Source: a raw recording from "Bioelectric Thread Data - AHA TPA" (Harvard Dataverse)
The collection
Bioelectric threads are fibrin threads seeded with human iPSC-derived cardiomyocytes (WTC-GCaMP6f), meant to carry excitation between pieces of heart tissue. This dataset tests delivering them by suturing. One healthy, isolated, perfused rat heart received three sutures in turn, with repeated trials that are not independent samples.

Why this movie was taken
It is one trial with suture 2 stitched in, the left ventricle in view and the electrode repositioned beforehand (site not recorded, probably the suture). The trigger channel shows 8 stimuli, at 0.53 s and then every 2.000 s (0.5 Hz); a stimulus does not imply a response. Left: raw fluorescence, grey (inferred green camera, gamma 0.7). Right: dF/F, 0-24.1%, square-root scale, black-purple-orange-pale yellow, against a running 4 s baseline, lightly smoothed, damped in dim areas. The channel mixes GCaMP6f calcium (human cells only) with weak rat-heart di-4-ANEPPS voltage signal (1-2%, brightening on depolarisation). Whole recording, 0-16.38 s: 546 frames of 30 ms, averaged from 1 ms frames. About 33 µm per displayed pixel, after 3x enlargement. Motion is not corrected, so flicker at edges and texture can be movement; glow beside tissue can be scattered light. Use of a contraction blocker is not recorded.

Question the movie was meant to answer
Does fluorescence in the suture or the heart change during pacing, where, and with what timing relative to the stimuli?

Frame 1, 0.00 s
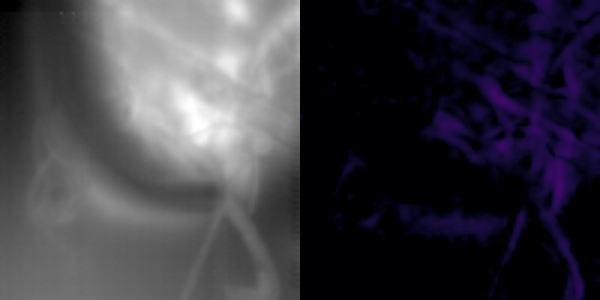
A rat left ventricle, kept alive by perfusion through its coronary arteries, carries a stitched-in fibrin thread seeded with human iPSC-derived cardiomyocytes. In a working myocyte, depolarisation opens L-type calcium channels, and the entering calcium releases more from the sarcoplasmic reticulum, driving contraction; gap junctions pass the excitation on. Only the human cells carry GCaMP6f, so a large, slow brightening confined to the thread would report their calcium, whereas the rat myocardium can add only a 1-2% voltage signal from di-4-ANEPPS. Pacing every 2 s, slow for a rat heart, asks whether the grafted cells fire with each stimulus and whether the ventricle follows. A signal in the thread alone would not prove that the two are electrically coupled.

The first stimulus is still half a second away, so nothing here can be a paced response. The strands leaving the ventricle's lower margin, probably the suture's free ends, and the tissue around their entry sit slightly above baseline. That could be residual calcium from a spontaneous beat of the human cells, but the weak signal also follows strands and surface texture across the ventricle, as movement of a beating heart would produce. One frame cannot separate these, and the preparation seems to be between large events.

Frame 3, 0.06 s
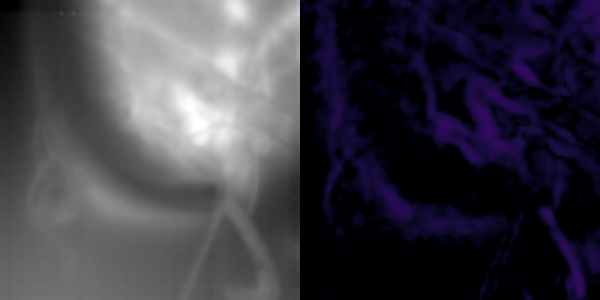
The ventricle probably shifts slightly here, with no sign that the heart or the human cells have started a new beat. The weak signal moves between surface strands and folds instead of rising across the myocardium, as a shared depolarisation reported by di-4-ANEPPS should. It also spreads along the curved band beyond the ventricle's margin, where there is no obvious muscle, so displacement or scattered light explains it better than excitation.

The tissue where the suture leaves the ventricle dims within 60 ms, and one free strand now shows only thin parallel edges. GCaMP6f in human iPSC-derived cardiomyocytes usually takes hundreds of milliseconds to decay, because the cells must pump calcium back into the sarcoplasmic reticulum and out through the membrane. This quick, patchy loss therefore weakens the earlier idea of residual calcium there. The other strand keeps its faint signal, so some calcium in it cannot be excluded. The first stimulus is still about 0.47 s away.

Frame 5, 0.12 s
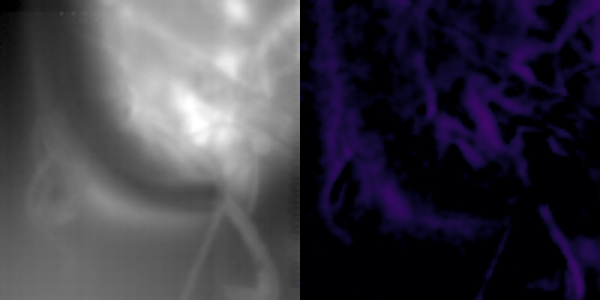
The ventricle still shows no beat, and the human cells show no new calcium release. The faint signal strengthens along some surface folds while it fades near the suture's exit, over about 60 ms. An action potential would brighten di-4-ANEPPS across neighbouring muscle, because gap junctions recruit it within milliseconds, so this opposed pattern fits a slow shift or relaxation of the wall better. An isolated rat heart in its own rhythm usually beats several times a second, so 0.12 s may be too short to include a spontaneous beat, and its absence does not mean the heart is quiescent.

The two free strands still differ. One now shows little more than a single thin edge, as a sideways shift would give. The other holds its signal almost steady, which slowly decaying GCaMP6f calcium could explain, but so could a strand resting slightly away from its average position. The first stimulus, about 0.4 s away, should help separate these.

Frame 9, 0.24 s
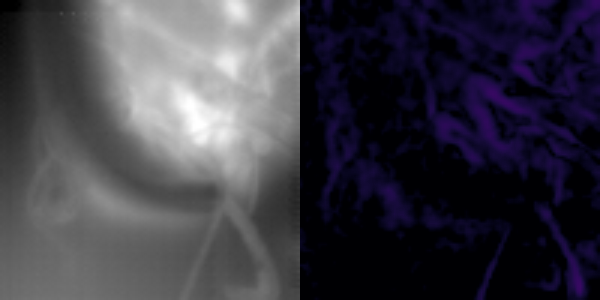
The rat ventricle has probably fired a beat of its own, about 0.35 s before the first stimulus. At 0.18 s the myocardium brightens together over most of its visible surface, where before the signal only moved between folds. Most of this is gone 30 ms later, and it is absent by 0.24 s. A weak, shared, brief rise fits di-4-ANEPPS reporting an action potential: strong repolarising potassium currents keep rat action potentials short, and gap junctions can spread excitation across this field within one 30 ms average. Lamp flicker is less likely, since the free strands barely change, but a single frame cannot exclude it.

The fold pattern then rearranges, as contraction after excitation could cause. Tissue at the suture's exit brightens and fades with the muscle, too quickly for GCaMP6f, so the human cells show no clear calcium release. The curved band also rises, probably by scattering the heart's light.

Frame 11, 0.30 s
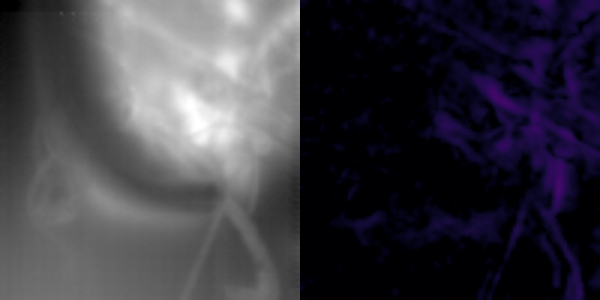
The rat ventricle is probably in the mechanical phase of the beat it seemed to fire at 0.18 s. In rat myocardium, force usually peaks roughly 100 ms after excitation, when the electrical signal is already fading, because calcium release and crossbridge cycling lag the action potential. Here the outer wall falls to baseline by 0.27 s, while sharp streaks build along folds nearer the suture and then hold nearly steady to 0.30 s, as a wall held in a shifted position would look. The free strands break into thin paired edges, which also suggests that they are being tugged sideways.

The tissue just above the suture's exit brightens as a narrow streak over 60 ms. Human cells there could be starting a GCaMP6f transient, but a surface fold nearby is equally strong, so displacement remains the simpler reading. Calcium should persist for hundreds of milliseconds and fill the thread. The first stimulus is still 0.23 s away.

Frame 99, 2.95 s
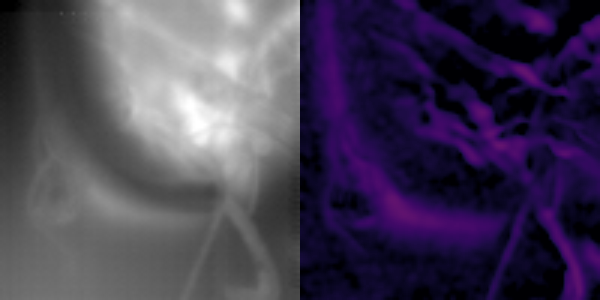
The human cells in one free strand have fired a full calcium release since the last frame and have cleared it by now. GCaMP6f begins to rise about 0.12 s after the stimulus at 0.53 s, first where the strand leaves the heart and about 0.08 s later at its bent end. That is roughly 5 cm/s over 4 mm, within the 4-24 cm/s reported for human cardiomyocytes on fibrin microthreads (PMC6004416). The signal peaks near 0.90 s, halves in about 0.2 s and is mostly gone by 1.5 s, as SERCA and sodium-calcium exchange would clear it. The short delay makes pacing a candidate, but the stimulus at 2.53 s brings no such response, so coincidence remains possible. The other strand shows no transient and probably carries few active cells.

A compact patch in the wall brightens weakly from about 0.6 s, strongly from 1.35 s, peaks near 1.8 s and fades within about 0.6 s, while adjacent muscle does not. These are probably other human cells, recruited more slowly.

The rat ventricle beats in its own rhythm, every 0.33 s, or about 184 per minute. A beat at 0.51 s precedes the first stimulus, and neither stimulus adds a beat or resets the next. The folds and the curved band climb above baseline, probably because the heart is drifting.

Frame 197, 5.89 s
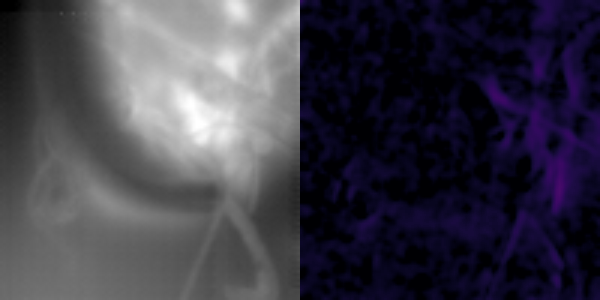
The rat ventricle keeps beating in its own rhythm, with no sign that the pacing drives it. The brief shared brightening recurs every 0.33 s, about 184 beats per minute, through to 5.74 s. The stimulus at 4.53 s falls between two beats, and the next arrives on schedule about 0.23 s later, whereas the stimuli at 0.53 and 2.53 s were followed after about 0.31 and 0.27 s. That steady slide is what two independent clocks produce, so the stimuli do not reset the heart's pacemaker. Folds hold still from 5.71 to 5.77 s around the rise, then rearrange, as contraction following a di-4-ANEPPS action potential would make them.

Between about 3.2 and 3.6 s the wall and the strands are displaced together, roughly 10-30 micrometres, more slowly than in a beat. This ends the elevation seen at 2.95 s, which was therefore mostly position. The heart has probably been pushed or has settled on its support.

The human cells stay quiet. Neither the active strand nor the wall patch shows a GCaMP6f rise after this displacement or after the stimulus at 4.53 s, although a release as large as the one at 0.9 s would be obvious. Tugging the thread did not excite it here, and this stimulus failed to capture it.

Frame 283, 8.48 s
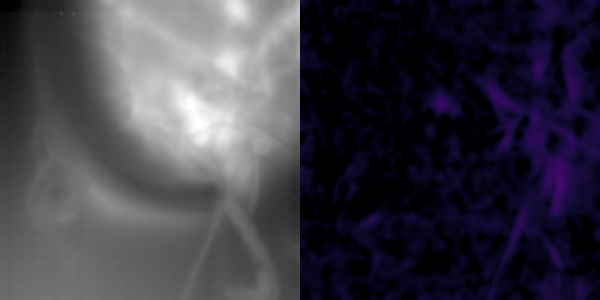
Human cardiomyocytes at two separate places in the wall have released calcium one after the other, while the strand stays quiet. The patch that fired near 1.8 s brightens again from about 6.15 s, peaks near 6.6 s and fades by about 7.3 s. A second patch, about 0.9 mm away, rises from about 7.6 s, peaks near 8.0 s and has faded to a trace by 8.48 s. Adjacent muscle moves with every rat beat but shows no such swell, so displacement cannot explain them. The gap of about 1.4 s is far too long for ordinary conduction over this distance, so these are probably independently firing groups of cells in stitched segments of thread. Both rise and fall more gradually than the strand did, which may mean that their cells are recruited out of step, or that tissue above them blurs the signal.

Pacing explains neither well. The first patch begins to rise about 0.4 s before the stimulus at 6.53 s, and the second about 1.1 s after it, so spontaneous firing is more likely.

The rat wall's rise at 8.33-8.36 s falls on its 0.33 s rhythm, simply spread over two frames. The folds shift just before it, probably as the muscle relaxes from the previous beat. Many rat beats pass without a human response, so the patches give no evidence of coupling.

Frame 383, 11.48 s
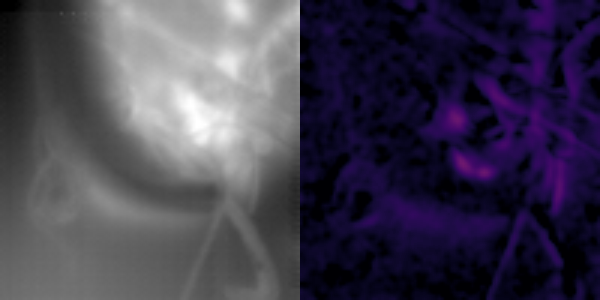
Human cells in the wall are firing again, and a new site has just joined them. The patch that fired near 6.6 s brightens from about 8.7 s, peaks near 9.1 s and is gone by about 9.75 s, then rises once more from about 11.0 s and is still bright at 11.48 s. From about 11.4 s a crescent-shaped site, roughly 1.5 mm away toward the suture's exit, brightens steeply. The nearby folds lie much as they did at 8.48 s, when the crescent was absent, so displacement alone explains it poorly. GCaMP6f in a stitched part of the thread is the simplest reading; its decay is still to come.

The timing does not follow the electrode. The patch rises about 0.2 s after the stimulus at 8.53 s but about 0.5 s after the one at 10.53 s, and it began before the stimulus at 6.53 s. The crescent follows the 10.53 s stimulus by about 0.9 s, late for direct pacing. The active strand is still quiet.

The rat ventricle continues at one beat every 0.33 s. Its beat at 11.30 s precedes the crescent, but the beats before it had no such follower, which argues against one-to-one coupling. From about 11.3 s the wall and strands again begin to shift slowly, as they did near 3.3 s, so the thread is being displaced as the crescent lights up.

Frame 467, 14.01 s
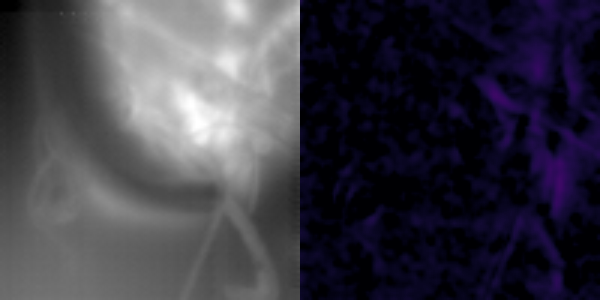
The active strand has fired a second large calcium release, and its human cells and those in the wall are now between releases. GCaMP6f rises in the strand from about 11.53 s, again first at the heart end and about 0.07 s later at the bent tip. It peaks near 11.8 s, halves in about 0.2 s and leaves a faint tail beyond 12.6 s. The crescent in the wall reached half its rise about 0.12 s before the strand's heart end, peaks near 11.7 s and then fades. The order suggests that excitation passed from wall cells into the strand, perhaps through gap junctions along hidden thread: over roughly 2 mm this would be only 1.5 cm/s. A shared trigger or separate firing could give the same order. The slow displacement of wall and strands, which ends near 11.8 s, overlaps the start, so stretch may also have contributed.

The release starts about 1.0 s after the stimulus at 10.53 s, too late for ordinary capture, and the stimulus at 12.53 s evokes nothing in strand, patch or crescent.

The rat ventricle keeps its rhythm of one beat every 0.33 s throughout, including while the strand fires; its beat at 13.89 s is on schedule. The folds reach a new position by 13.83 s, hold it through the rise, then return by 13.95 s. Probably the muscle relaxes, fires an action potential, then contracts. Neither tissue visibly drives the other.

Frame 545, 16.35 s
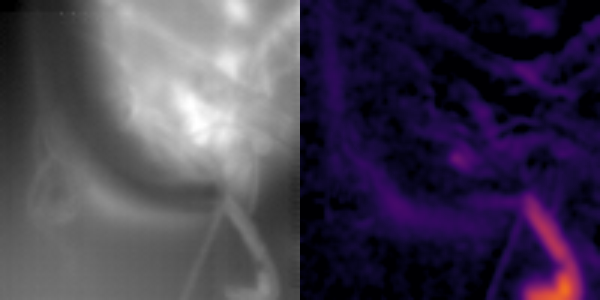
Human cardiomyocytes in the thread are finishing a third large calcium release. The crescent in the wall brightens first, from about 15.7 s, and peaks near 15.95 s. The active strand follows about 0.13 s behind, rising from about 15.83 s at its heart end and about 0.08 s later at its bent tip. It peaks near 16.1 s and has fallen to about a third by 16.35 s without changing position, as expected when SERCA and sodium-calcium exchange clear calcium. The same order, with nearly the same lag, was seen near 11.5 s, which strengthens the idea that wall cells can lead the strand, perhaps through gap junctions along hidden thread. No slow displacement precedes this release, so stretch is not required. The compact patch that fired just before the second release shows no comparable rise now, so it is not needed either.

The last stimulus was at 14.53 s. The strand fires 1.3 s later, so spontaneous firing is likelier than capture. The other strand shows only faint edges.

The rat ventricle beats every 0.33 s straight through the event, with no sustained rise and no extra or shifted beat, so coupling remains undemonstrated. A short glow along the ventricle's lower margin beside the exit rises in step with the strand and is probably its scattered or reflected light.

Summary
Two excitable tissues kept separate rhythms here. Rat ventricular myocytes depolarise together every 0.33 s, about 184 times per minute, seen as brief, weak di-4-ANEPPS rises with wall movement. All 50 beats fit one period within about 20 ms. Human cardiomyocytes release calcium from the sarcoplasmic reticulum and clear it over hundreds of milliseconds, which GCaMP6f reports as slow, local brightening.

One free strand fired three times, starting near 0.65, 11.53 and 15.83 s. Each time the signal ran from the heart end to the tip at about 5 cm/s, peaked 0.25-0.3 s after onset and halved in about 0.2 s. Human cells in the wall fired too. One patch peaked near 1.8, 6.6, 9.1 and 11.3 s, another near 8.0 s, and a crescent near 11.7 and 15.95 s, each time shortly before the strand's peak. Wall and strands also shifted slowly near 3.2-3.6 and 11.3-11.8 s.

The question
The movie answers this largely. Fluorescence clearly changes in the suture, in the strand and at probable human sites in the wall. The strand events start about 0.12, 1.0 and 1.3 s after the preceding stimulus. Only the first could plausibly be paced, and with three events one such match would arise by chance about a fifth of the time. The other seven stimuli have no prompt strand response. In four paced trials of this suture, six strand events accompany 32 stimuli and only this one is prompt; an unpaced recording of the same heart also contains one strand event, so the strand fires spontaneously. The wall sites keep no fixed delay either, and one rise began before its nearest stimulus. In the rat heart, the delay from stimulus to next beat slides steadily from 0.31 to 0.01 s, as independent clocks would give, and no beat is added or reset. Reliable capture is absent in strand and heart; coupling is undemonstrated.

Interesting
First, the crescent leads the strand by about 0.12 s near 11.5 and 15.8 s, yet the first strand event had no crescent, and in an unpaced and another paced recording the crescent followed the strand. Excitation may cross in either direction and sometimes fail, slowly at about 1.5 cm/s. Cardiomyocytes on fibrin microthreads conduct at about 4-24 cm/s (PMC6004416), so the strand's 5 cm/s is ordinary and the crossing slow. My confidence is moderate for the order, low for conduction. Activation maps from the original 1 ms frames would test it.

Second, the strand fires rarely, at intervals of about 10.9 and 4.3 s, while cells on such threads beat near 1 Hz in culture (PMC6004416), and the other strand stays nearly silent. Immature pacemaking, perfusate temperature, damage from suturing or uneven survival could explain this. I am confident of the timing, not of the cause. A stimulus-strength series and histology of both strands would help.

Third, the slow shift comes about every 8 s with or without pacing, so its source is probably the preparation or perfusion rather than the stimuli. Across six recordings the strand fired within about 0.4 s of three of eleven shifts, more than its rare firing predicts, but most shifts triggered nothing and the trials are not independent. Stretch might help to trigger firing; confidence is low. Controlled tugging with motion tracking, with and without a stretch-channel blocker, would test it.

